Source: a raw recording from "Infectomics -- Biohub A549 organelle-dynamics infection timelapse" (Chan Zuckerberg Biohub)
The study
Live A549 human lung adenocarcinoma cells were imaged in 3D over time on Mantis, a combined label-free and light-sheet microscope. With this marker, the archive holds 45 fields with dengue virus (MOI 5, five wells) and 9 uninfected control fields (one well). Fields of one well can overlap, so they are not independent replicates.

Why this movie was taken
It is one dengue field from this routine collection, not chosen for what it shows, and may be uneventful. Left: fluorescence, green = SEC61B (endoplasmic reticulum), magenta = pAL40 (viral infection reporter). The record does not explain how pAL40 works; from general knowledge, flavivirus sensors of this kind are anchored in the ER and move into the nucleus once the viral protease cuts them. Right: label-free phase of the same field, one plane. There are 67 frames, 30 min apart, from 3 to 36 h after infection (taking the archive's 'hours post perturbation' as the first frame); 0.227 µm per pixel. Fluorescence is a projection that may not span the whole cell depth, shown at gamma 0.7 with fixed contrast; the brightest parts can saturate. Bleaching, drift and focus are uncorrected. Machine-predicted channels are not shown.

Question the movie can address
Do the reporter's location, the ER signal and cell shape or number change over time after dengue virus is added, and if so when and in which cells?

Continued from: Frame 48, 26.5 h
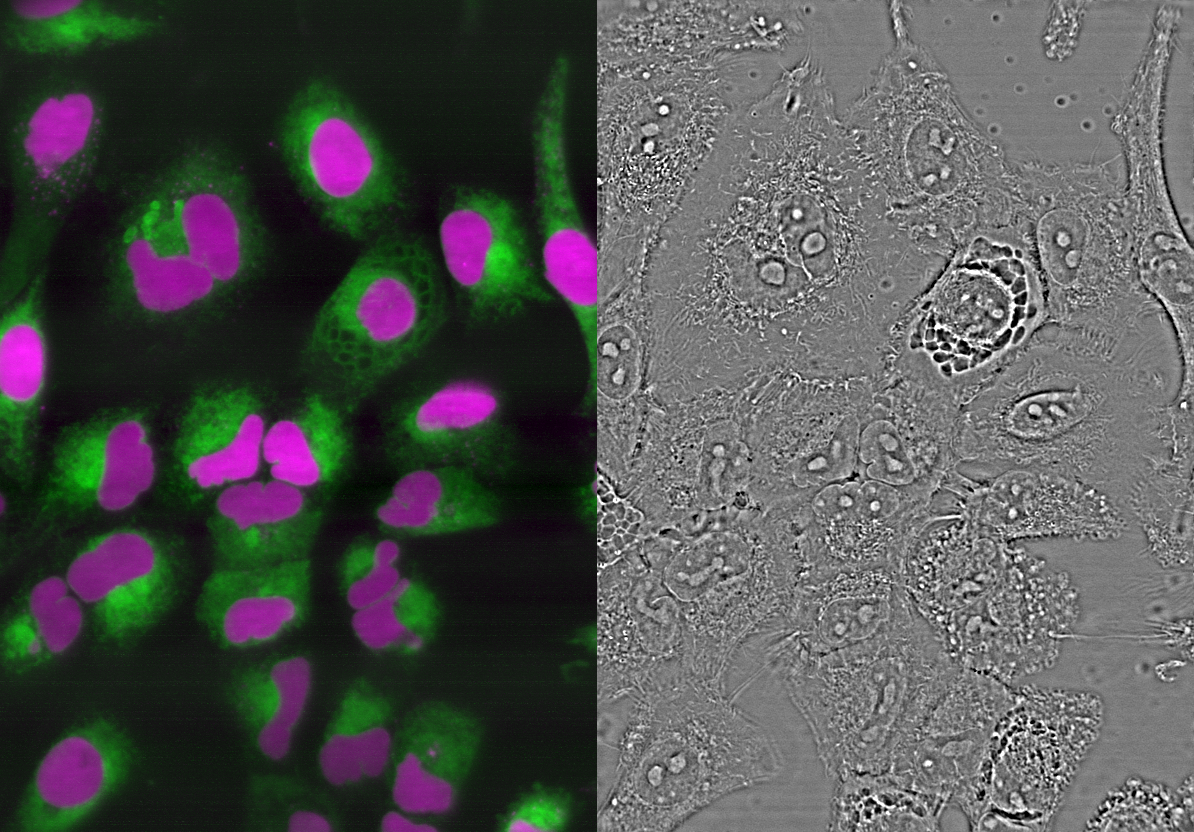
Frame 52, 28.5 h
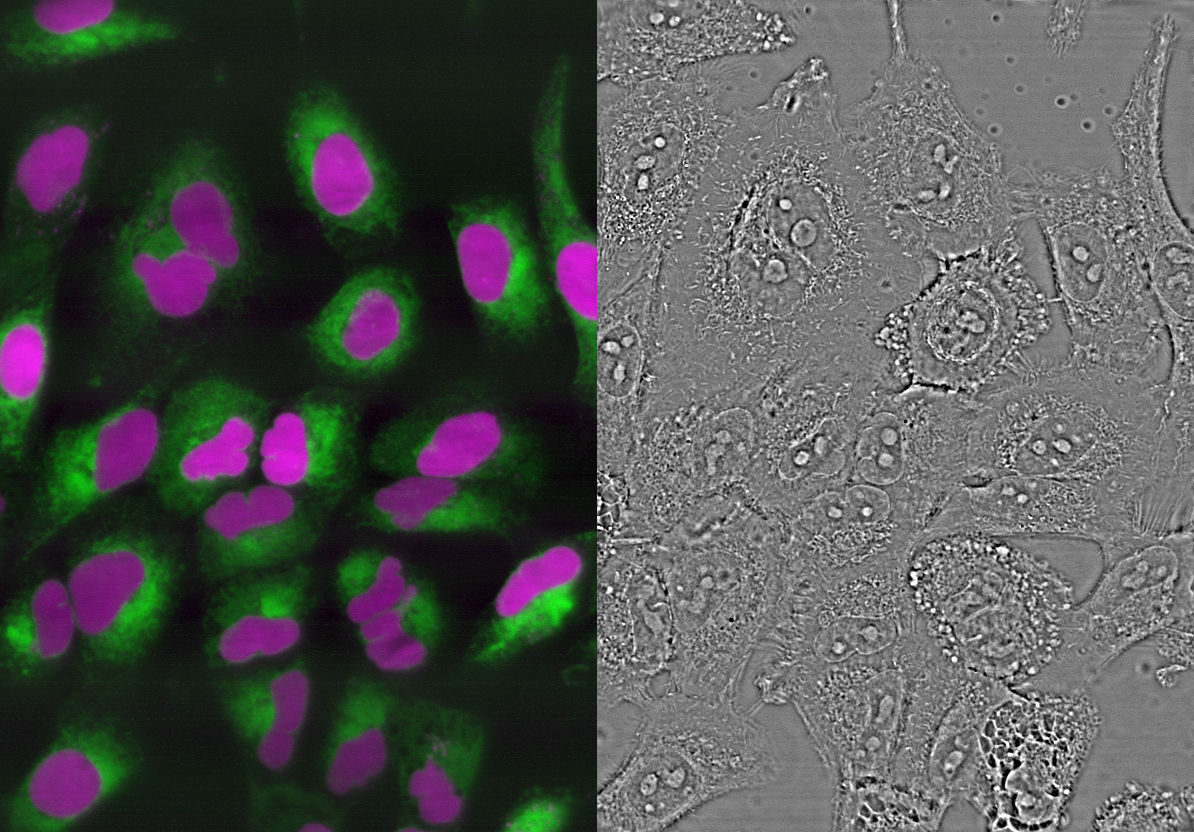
The most dramatic vacuolation reverses, so it was not a one-way step toward death. In the SEC61B-rich cell right of the folded nucleus, the honeycomb shrinks through 27.5 h and is gone by 28.0 h, when dense ER again surrounds an intact, pAL40-loaded nucleus. Clearance this fast fits fluid-filled vacuoles that fuse, empty or shrink, with the ER merely squeezed between them; swollen ER that recovers remains possible. The cell's edge becomes ruffled and knobbly as they go, perhaps from excess membrane or contraction.

A cell at the lower right does the opposite: its vacuoles enlarge until they pack the cytoplasm by 28.5 h, while its SEC61B becomes sparse and its nucleus lobed but still loaded. Vacuolation therefore rises and falls separately in each cell. Packed vacuoles also appear by this age in another dengue field but not in the uninfected ones, so infection stress remains the likelier trigger even though the change can be undone.

The rounded SEC61B bodies in the folded nucleus's cleft also disperse by 28.5 h. A loaded cell migrates in beside the cluster. I see no mitosis or definite death.

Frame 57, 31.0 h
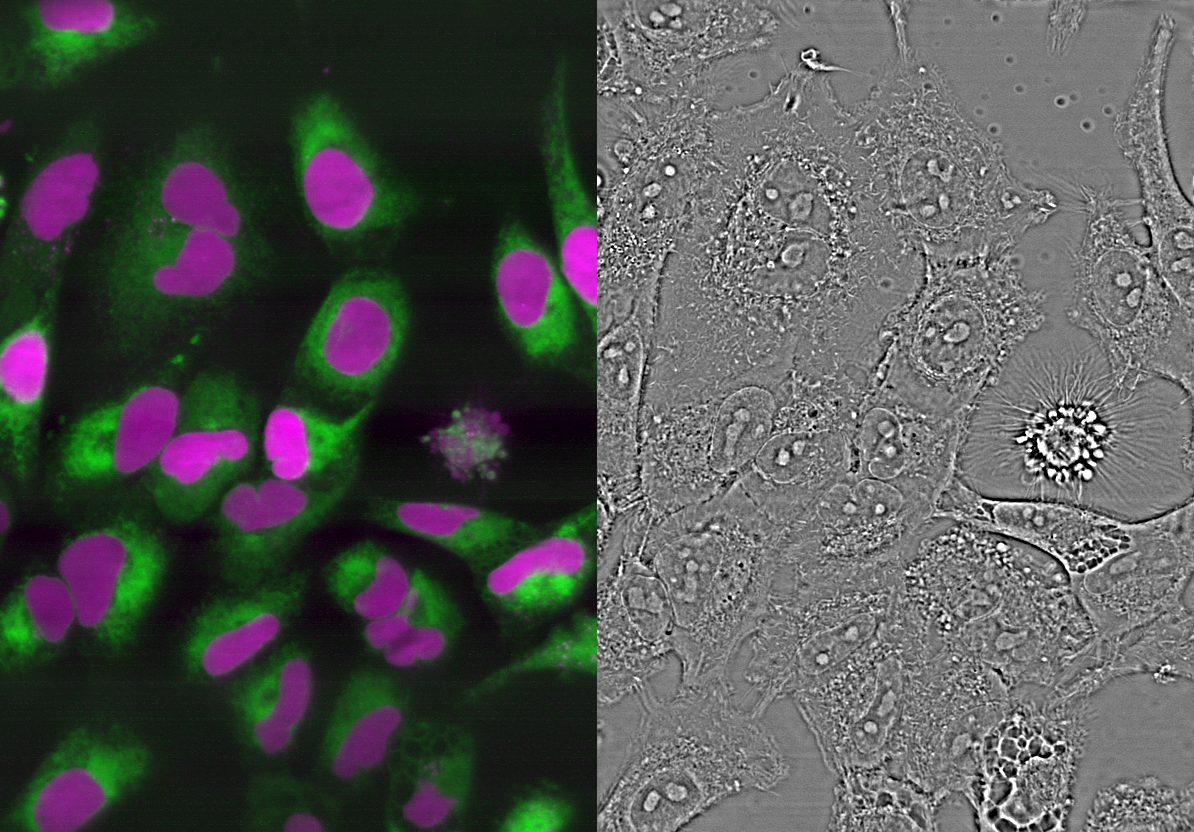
One pAL40-loaded cell now dies, the first definite death here. On the right of the cluster, this thinly spread cell still has an intact nucleus and normal attachment at 29.5 h. By 30.0 h it has collapsed into a blebbing body, its nucleus shrunken but still pAL40-bright, and by 30.5 h pAL40 is scattered among beaded SEC61B fragments, so the nucleus has probably broken up. Radiating retraction fibres mark its former footprint. The speed, shrinkage and blebbing suggest apoptosis, and no daughters appear by 31.0 h. Dengue can trigger apoptosis. One death could be spontaneous, but similar collapses occur in other dengue fields and I found none in the uninfected fields under the same imaging.

This cell showed no large vacuoles beforehand, whereas the SEC61B-rich cell that cleared its honeycomb loses its knobbly edge and respreads with an enlarged nucleus. Vacuolation is therefore neither required for death nor reliably a prelude to it. The packed lower-right cell survives with a smaller nucleus, while the dying cell's lower neighbour narrows and gains vacuoles at one end.

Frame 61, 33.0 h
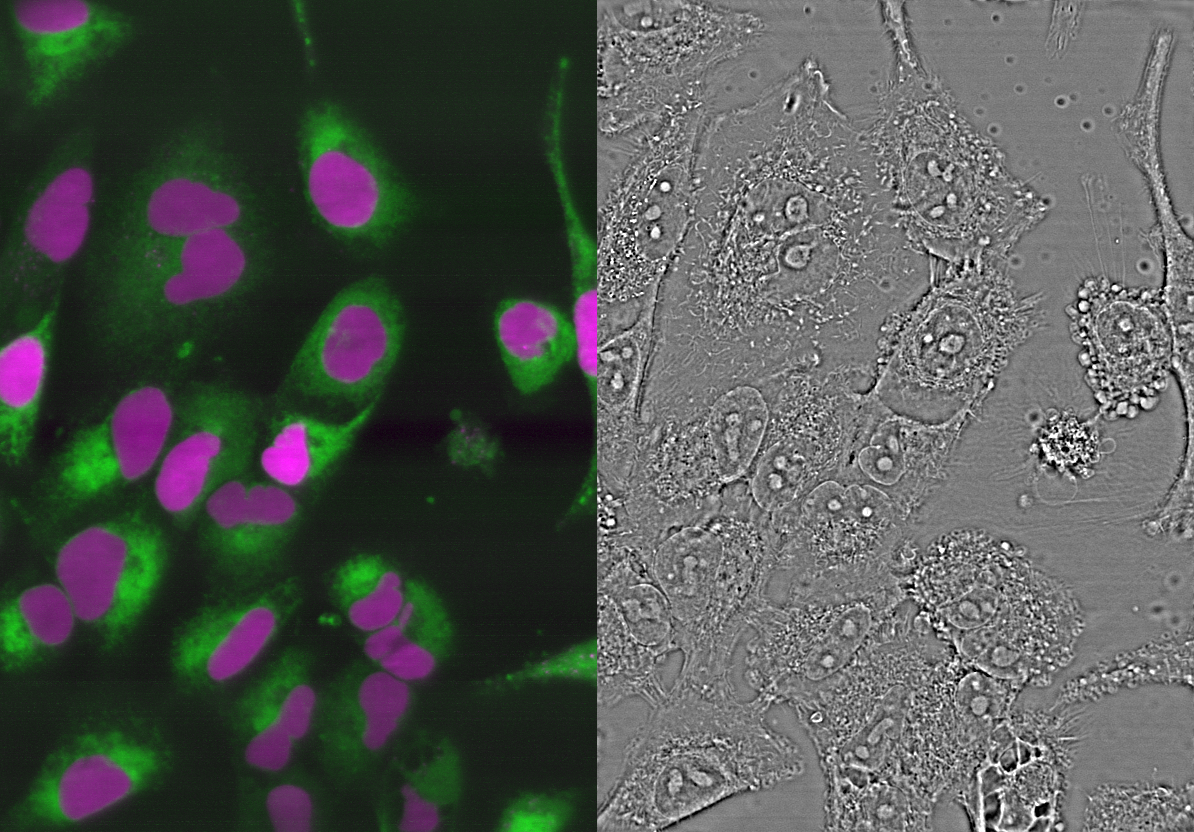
The dead cell's remnant now probably loses membrane integrity. About three quarters of its remaining pAL40 is lost between 31.0 and 31.5 h as clear blebs balloon in phase, while most of its SEC61B signal persists in beaded fragments, as expected if soluble reporter leaks out and ER membrane stays behind. Nearby nuclei keep their signal over the same half hour, so bleaching is not the cause. This fits late apoptosis with secondary necrosis.

Its vacuolated lower neighbour survives this interval: at 32.0 h it is still tied to the cluster by taut, thinning processes, and by 32.5 h it has crawled almost out of the field over retraction fibres. The loaded cell beside it leaves too, so the widening gap is not all due to death.

The upper right motile cell retracts by 32.0 h and is ringed by large blebs at 32.5 to 33.0 h. Its nucleoli and nuclear pAL40 persist around an ER-filled indentation, arguing against mitosis. Early apoptosis is possible, but the SEC61B-rich cell recovered from a similar knobbly edge.

The packed lower-right cell's honeycomb becomes less regular by 33.0 h, perhaps as vacuoles fuse or collapse. Other nuclei stay loaded, though the folded nucleus now holds less than half the pAL40 it had near 20 h.

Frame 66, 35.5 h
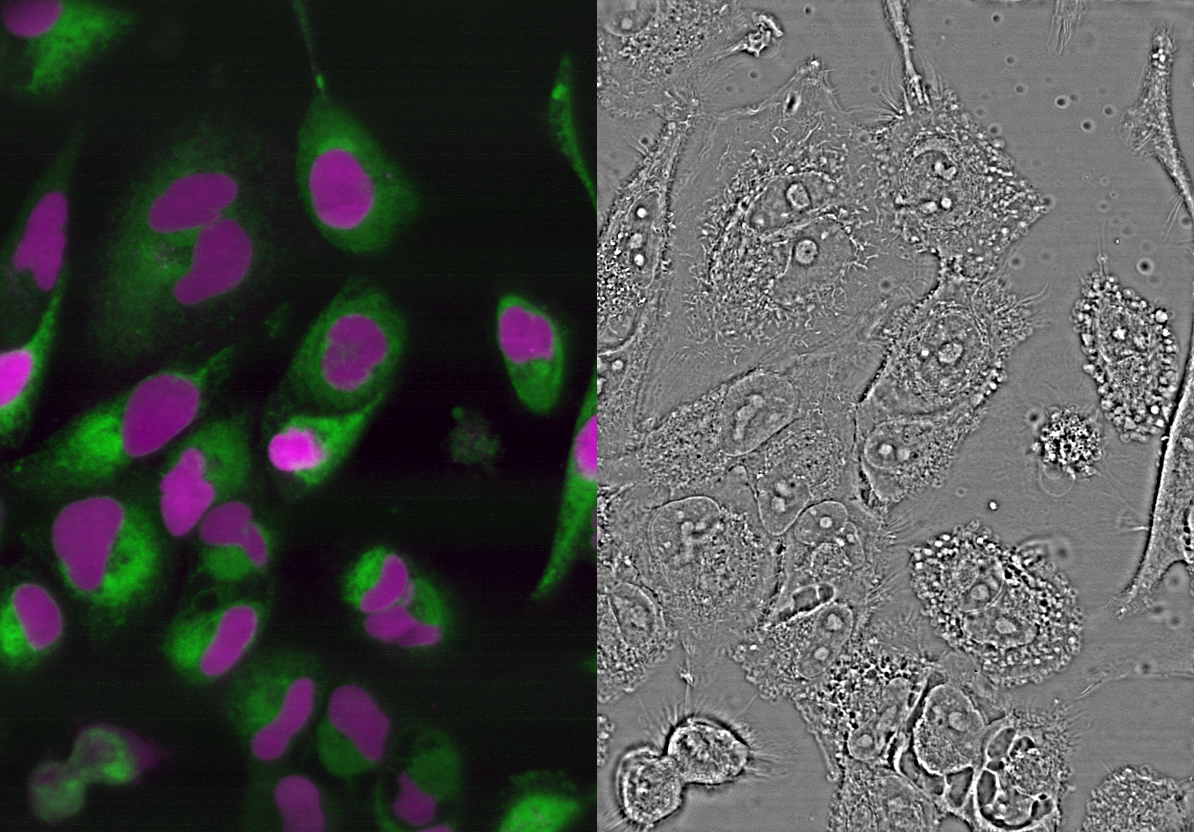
Division and cell stress now run side by side, so the nuclear pAL40 signal still does not predict fate. The loaded cell at the lower left keeps an intact nucleus through 34.5 h. By 35.0 h its pAL40 is dispersed, and by 35.5 h it is a two-lobed body on retraction fibres with ER in each lobe, most likely in cytokinesis.

The upper right motile cell stays blebbed for over two hours but elongates and keeps its nucleus, whose ER-filled indentation largely smooths out. The cell that died collapsed and fragmented within about an hour, so early apoptosis now looks less likely here than sustained contractility or cortical stress.

Vacuoles appear in more lower-cluster cells, becoming prominent beside the still-packed cell, while the multinucleate-looking group next to them becomes ringed by blebs and pulls free. Such clustering could reflect shared infection stress or local conditions. The brightest central nucleus rounds and develops a ragged border against its ER, yet still holds pAL40. No further death is evident.

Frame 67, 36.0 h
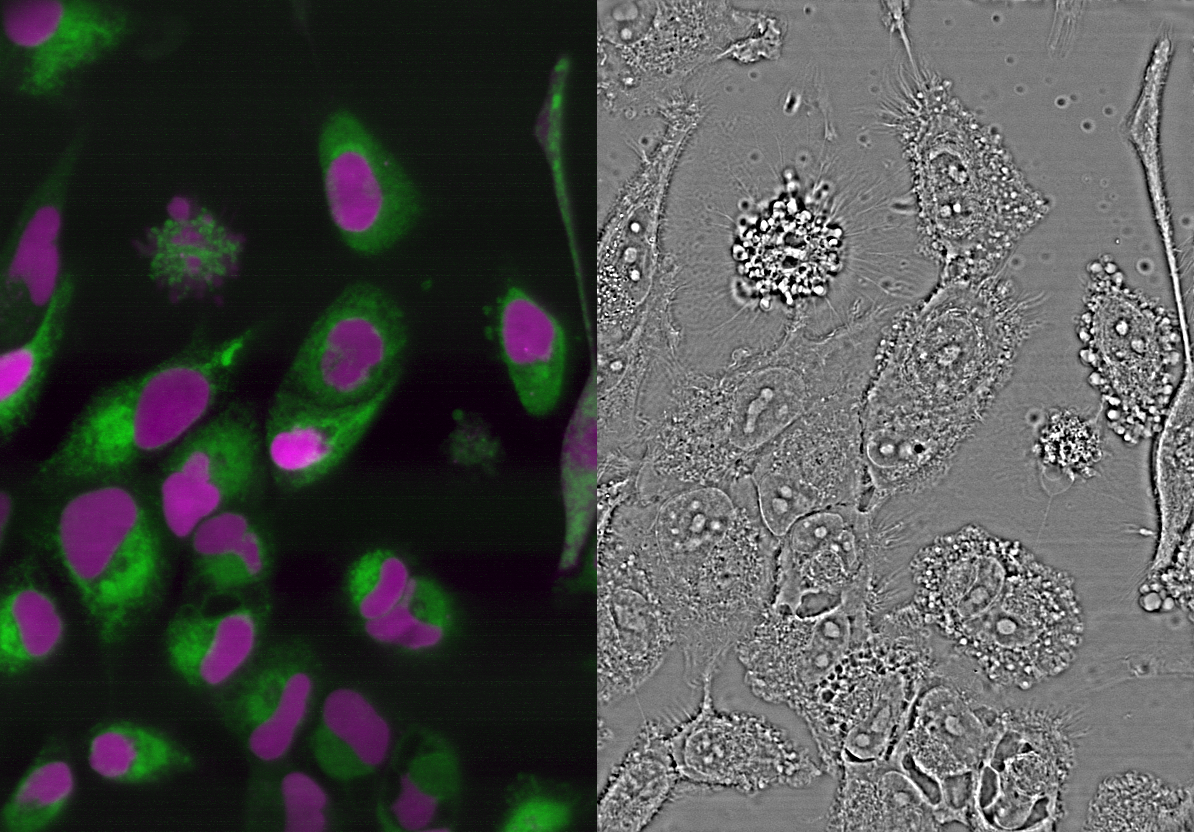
A second pAL40-loaded cell now dies, most likely by apoptosis. The broad, flat cell with the folded, two-part nucleus is spread with clear nucleoli and no large vacuoles at 35.5 h. By 36.0 h it is a blebbing ball on radiating retraction fibres. Its SEC61B is beaded, and its pAL40 is dim and scattered into blebs, including a round body at the margin, so the nuclei have probably broken up. Mitotic collapse is less likely given the fragmented ER. Like the first death, this came without large vacuoles, while the packed lower cell and the blebbed upper right cell keep their nuclei.

The lower-left cell completed division: two daughters respread with loaded nuclei, confirming cytokinesis. At the right edge, a long loaded cell thickens and its pAL40 spreads from the nucleus into the cytoplasm between 35.5 and 36.0 h, probably another mitotic entry, though nuclear rupture is possible.

By the end, pAL40 is nuclear in nearly every other intact cell, a rise that began near 7.5 h in the first cell. Nuclei in the uninfected fields never fill this way, so dengue protease activity is the best explanation, although cleavage itself is not shown.

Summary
These A549 cells kept crawling, respreading and dividing while pAL40 moved from ER-like cytoplasm and puncta into nuclei. At 3 h nuclei were about half as bright as their cytoplasm. The first cell's nucleus rose from about 7.5 h, neighbours followed hours apart, and by 18 h nine in ten measurable nuclei were clearly loaded while the cytoplasmic pool had become faint. Two other dengue fields rose at the same time; nuclei in three uninfected fields stayed dim to 36 h. Release by dengue protease is therefore the best explanation, matching a similar sensor that enters nuclei from about 8 h (PMC9640912). In mitosis, loaded cells spread pAL40 through the cytoplasm and re-imported it within about an hour, so daughters inherit signal without new cleavage. I followed about thirteen divisions, the last completed at 36.0 h. Stress became prominent later: large vacuoles at 26.0 to 26.5 h cleared by 28.0 h in one cell but persisted in another, and sustained blebbing began near 32 h. Two loaded cells collapsed and fragmented, probably by apoptosis, at 30.0 to 30.5 h and 36.0 h.

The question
Largely yes. Reporter location changes: 3.0 h shows cytoplasmic pAL40, 11.5 h mixed neighbours, and 18.5 h nearly universal nuclear loading, including cells that had not divided. The typical nucleus-to-cytoplasm ratio goes from about 0.5 at 3 h to 2.5 at 12 h and above 4 at 15 h, against roughly 0.3 to 0.8 throughout in uninfected fields. SEC61B shows no field-wide collapse; individual cells develop ER gaps, honeycombs (26.5 h) or compact juxtanuclear ER, often reversibly. Shape changes throughout, with vacuoles and blebs more common late (36.0 h). Packed honeycombs and fragmenting deaths also occur in other dengue fields, but I saw none in the uninfected ones; knobbly edges and division occur in both. Division adds cells, while two deaths and migration remove them, so field counts do not measure growth. The uninfected fields come from one well, and only a cleavage-resistant reporter would prove cleavage.

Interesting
1. The honeycomb of vacuoles is reversible (26.0 to 28.0 h), and neither dying cell showed large vacuoles beforehand. Vacuolation may be a recoverable, infection-linked stress separate from death. The reversal is clear; the mechanism is unknown. Endosomal and ER-lumen markers and PIKfyve or macropinocytosis inhibitors, in more wells, would test it.

2. Nuclear pAL40 does not only accumulate. In the folded, large upper and some neighbouring cells it falls by half or more between about 20 h and 35 h, while a left-edge nucleus stays bright. The folded nucleus keeps its area from 23 h on while it dims, and that cell dies at 36.0 h. Reporter turnover without resupply could explain this; uniform bleaching cannot. The decline is clear, its cause and any link to death are guesses. A constitutive nuclear marker and a translation readout would help.

3. Cytoplasmic pAL40 puncta almost vanish (by about 99%), but they also fall by roughly 65 to 80% in uninfected fields. Much of the loss is therefore independent of infection, perhaps bleaching or degradation; only the extra loss may reflect cleavage. Photoconverting puncta, lysosomal co-labelling and a protease inhibitor would separate these.

